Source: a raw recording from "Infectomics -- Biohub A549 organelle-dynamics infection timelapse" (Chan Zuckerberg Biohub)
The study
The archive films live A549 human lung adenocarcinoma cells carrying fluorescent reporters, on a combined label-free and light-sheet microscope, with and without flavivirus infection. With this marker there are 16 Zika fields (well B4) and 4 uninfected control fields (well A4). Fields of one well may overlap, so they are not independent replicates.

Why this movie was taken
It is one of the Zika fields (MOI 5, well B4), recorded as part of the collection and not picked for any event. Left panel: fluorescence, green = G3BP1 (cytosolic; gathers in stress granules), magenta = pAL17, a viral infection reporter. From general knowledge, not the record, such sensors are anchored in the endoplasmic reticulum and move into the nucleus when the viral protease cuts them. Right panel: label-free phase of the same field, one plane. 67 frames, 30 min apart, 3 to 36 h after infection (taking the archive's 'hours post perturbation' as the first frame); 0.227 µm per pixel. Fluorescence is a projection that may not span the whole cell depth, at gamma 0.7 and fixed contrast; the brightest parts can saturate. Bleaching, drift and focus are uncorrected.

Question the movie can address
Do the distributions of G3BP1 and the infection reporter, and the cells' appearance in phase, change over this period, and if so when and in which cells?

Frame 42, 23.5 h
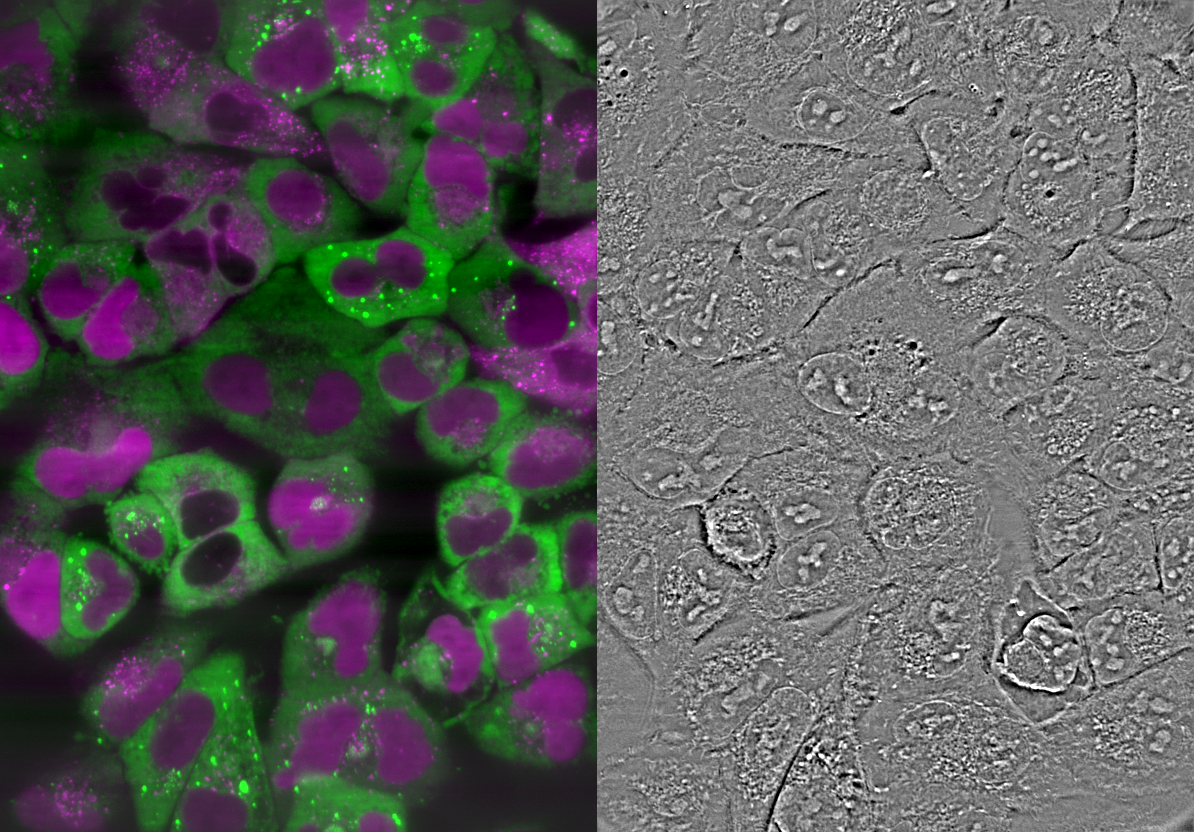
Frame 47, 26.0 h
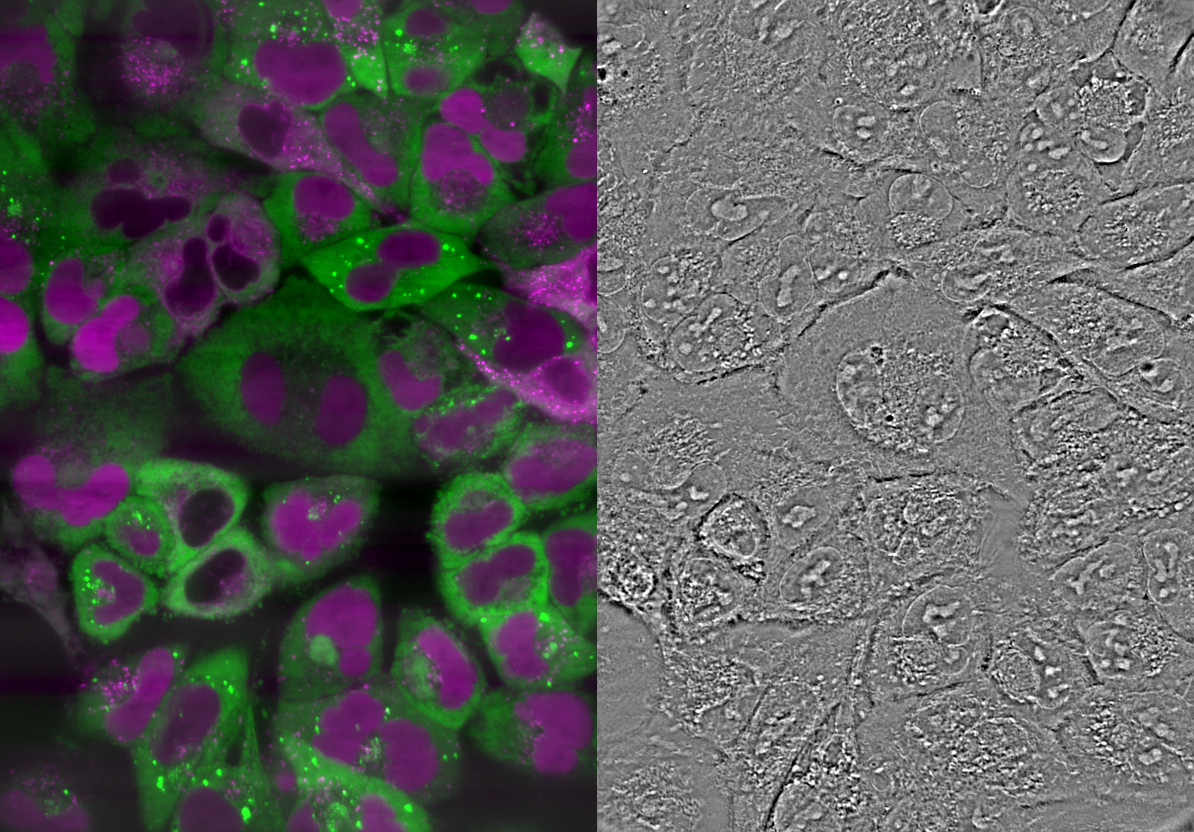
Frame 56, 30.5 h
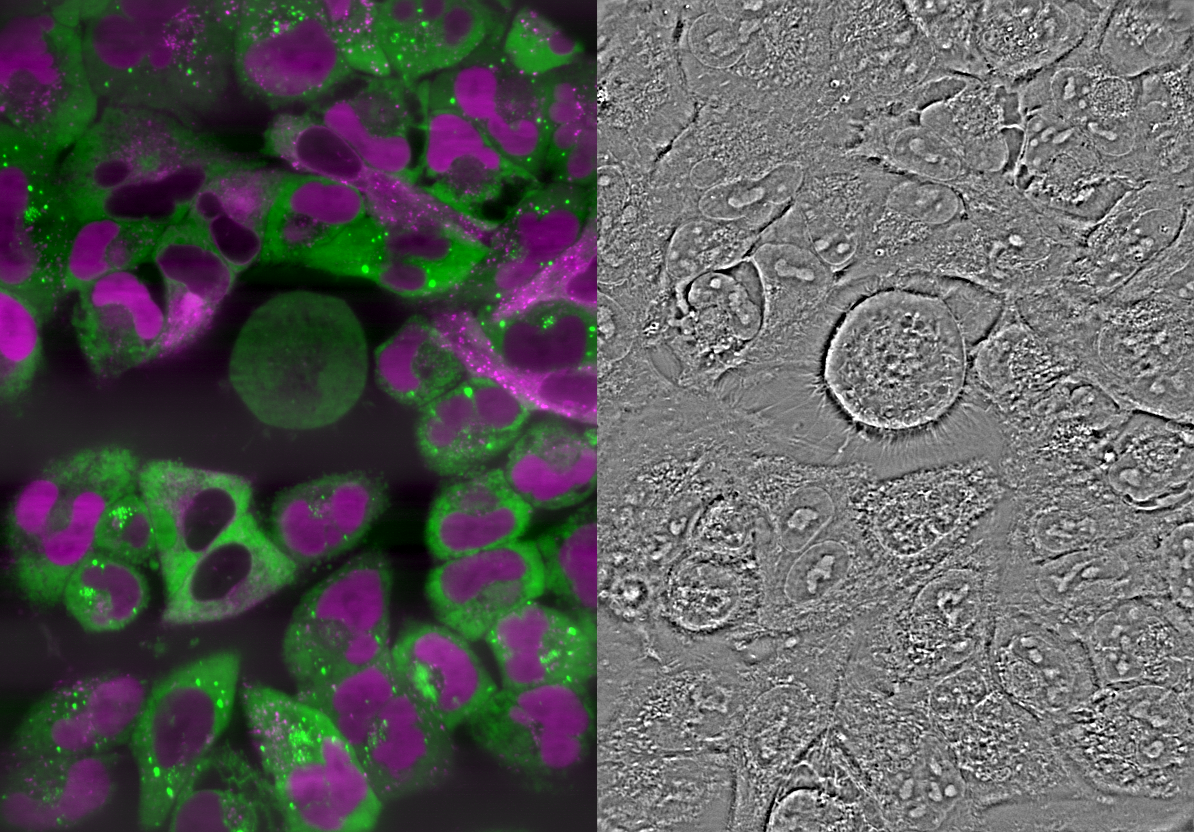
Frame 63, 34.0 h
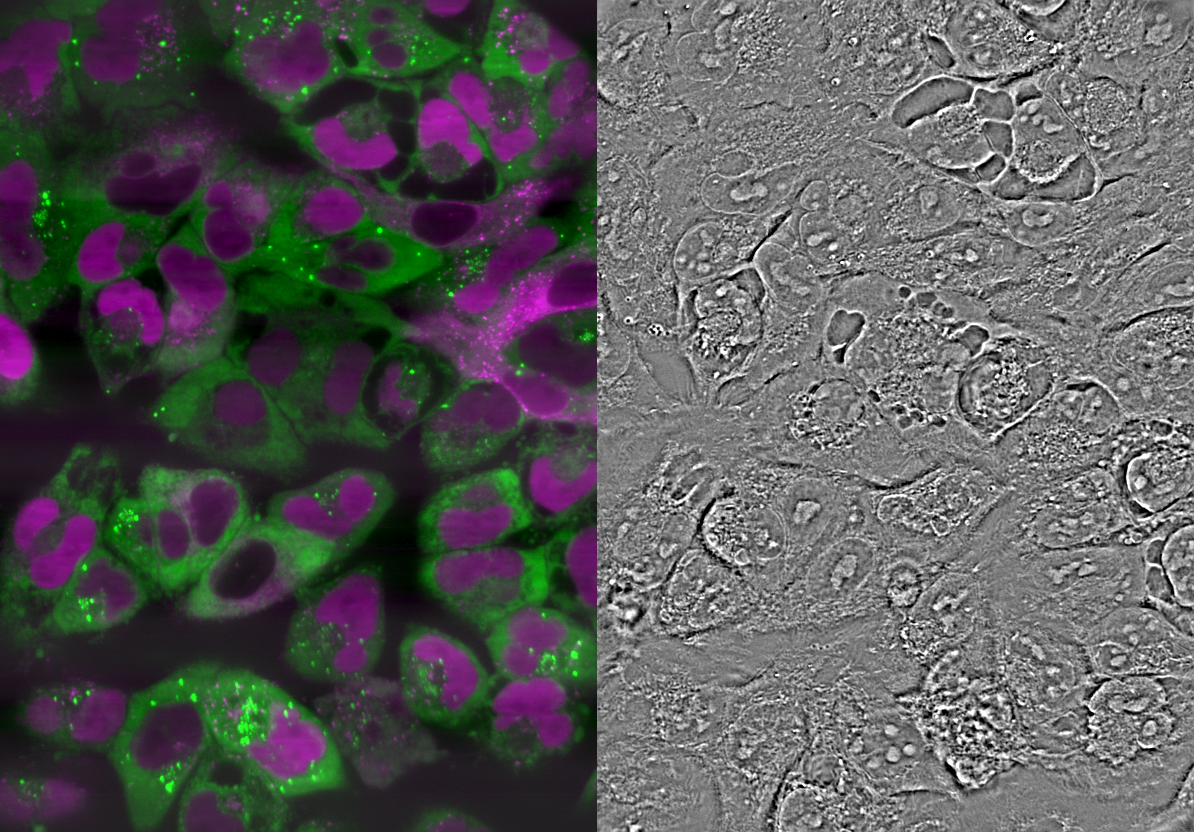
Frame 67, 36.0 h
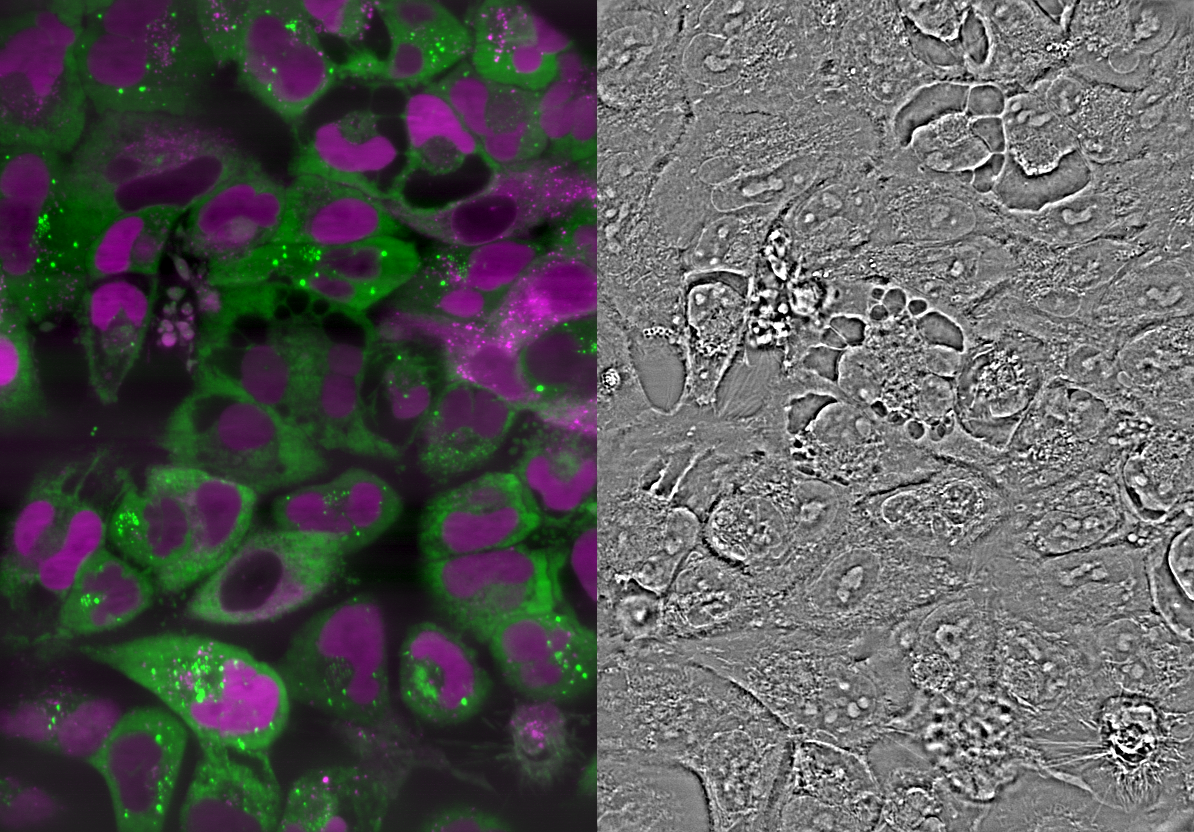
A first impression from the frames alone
A granule-bearing cell appears to pass a lobe and then its nucleus into a reporter-dark neighbour, whose nucleus gains reporter over the same hours. Seen: from about 30.5-31 h a rounded G3BP1 lobe indents the dark-nucleus cell. By 33 h the lobe holds a reporter-positive nucleus. By 34-36 h two nuclei lie side by side within what looks like one outline, while the granule cluster stays on the left. The recipient nucleus, dark for about 14 h after its division, roughly doubles its reporter (notes), while its sister touching the same cell below stays dark. Inference: partial cell-in-cell entry, fusion, or contact-dependent transfer of virus, protease or soluble nuclear reporter could link the two events. Overlap in projection plus a coincidental late conversion is the main alternative.

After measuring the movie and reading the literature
Infected cell pushes its nucleus into its neighbour
In one pair of cells in a Zika-infected culture, a cell pushes out a rounded lobe, withdraws it, then pushes out another that takes in its nucleus, indenting or sliding across its neighbour; the neighbour's infection signal rises over the same hours, but the border seems to persist and a causal link is untested.

Two tests that would decide this could not be run: a z-stack or membrane marker to show whether the border is continuous, and more events to test causation. What follows rests on one pair of cells.

Late in this Zika movie a compact cell with bright G3BP1 granules pushes into its larger neighbour. At 30.5 h a smooth crescent appears within the neighbour's outline, containing G3BP1 but no ER reporter, with a matching phase rim. It grows, is gone at 32 h, returns at 32.5 h, and at 33 h holds part of the granule cell's nucleus, pinched at the neighbour's edge. By 34.5-35.5 h the nucleus is mostly across, and the granules stay behind. This is seen. That it is a bleb-driven, incomplete cell-in-cell entry is inferred; a projection could make sliding over or under look like entry, although displaced ER and the pinched nucleus suggest real indentation.

Fusion is unlikely but not excluded. An edge line still crosses the nucleus at the end, and G3BP1 stays higher in the neighbour. Against this, the ratio narrowed from about 2.1-2.4 to 1.6-2.0, with 1.2-1.5 at frames 59-60.

The neighbour's nuclear reporter rises from 56-68 (25.5-30 h) to 167 at 36 h while its sister stays dark. The start is best dated 31-32.5 h, because earlier excursions (recipient 92-95 after division, sister 84 once) blur the first points. So the rise follows or accompanies the lobe within about two hours. The two touching nuclei also converge near 155, as sharing would predict; the recipient is higher only in the last two frames, and the donor shows no sustained loss.

The neighbour's own earlier infection remains the best reading. Of five initially dark nuclei followed, three converted by 36 h, and two of those three had no lobe seen entering. The ER signal falls as the nucleus fills, although the spots are noisy and the sister's also dips. Virus newly delivered by the lobe would be too slow: a related dengue reporter begins about 8 h after infection. Rapid transfer of protease or reporter is not excluded; its support is one of one lobe-receiving cell.

None of five other movies showed the event, but viewing was sparse, so no link to infection is claimed. The record has no paper. Entosis in adherent cultures (PMC5624876) is the nearest known case; what is left as new is a single incomplete, retracting entry in an infected culture.

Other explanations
- Full fusion (about 4%): predicts loss of the border and rapid mixing of G3BP1. A line and a G3BP1 gap remain, though the gap narrows, which goes partly with this rival.
- Passive transfer of soluble nuclear reporter through a pore (about 6%): the convergence at about 155 fits. Against: no fall in the donor, G3BP1 gap, recipient slightly higher at the last two frames. Continued synthesis in the donor could hide a loss.
- Transfer of active protease or virus through the contact (about 7%): protease could act quickly and is not excluded. New virus through the lobe is too slow; earlier spread across the hours-long border is possible but would not need the lobe.
- Reverse order, the recipient's own infection making it easier to enter (about 8%): fits the timing, untested.
- Vertical overlap without indentation (about 10%): the ER-empty rounded lobe, phase rim and pinched nucleus speak against it; projection cannot exclude it.
- Illumination bands or bleaching as cause of the rise: unlikely, the adjacent sister does not rise.

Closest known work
- PMC5624876 (opened, passages), the nearest: entosis in adherent A431 and MCF7 cultures, constant rate 1.5-2%. Same: a live cell enters a like neighbour in adherent culture. Differs: complete internalisation in a vacuole, no virus. Left as new: one incomplete, retracting entry with nuclear squeeze in an infected A549 culture, filmed beside the neighbour's reporter rise.
- PMC9640912 (opened, passages): ER-anchored protease reporter moving gradually to the nucleus from about 8 h in dengue. Same reporter logic; differs: no neighbour invasion.
- PMC10723532 (opened, passages): Zika material passing through thin tunnelling nanotubes, including in A549. Differs: not a wide nucleus-bearing lobe.
- PMC4091095 (abstract only): polarised actin and LPAR2 in homotypic invasion; low adhesion, uninfected.
- PMC5505699 (abstract only): mitosis-driven entosis; neither cell divides at 30-36 h here.
Checks gave no Zika cell-in-cell paper; a last query on virus-induced cell-in-cell was refused for lack of calls, so the search is incomplete.

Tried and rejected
- Automated nuclear segmentation merged the two cells; replaced by hand-placed discs, checked on an overlay for frames 52-67 but not for the earlier frames or cells A, B and C.
- Rise as illumination or bleaching: set aside, sister flat.
- Lobe as noise: rejected, ER displacement, G3BP1 and phase agree.
- Cell in B4_001001 pressed against a dark neighbour that stays dark: set aside as a counterexample, because no lobe visibly enters.
- Right-middle rounded cells of the main movie looked engulfed; better read as vacuolating.

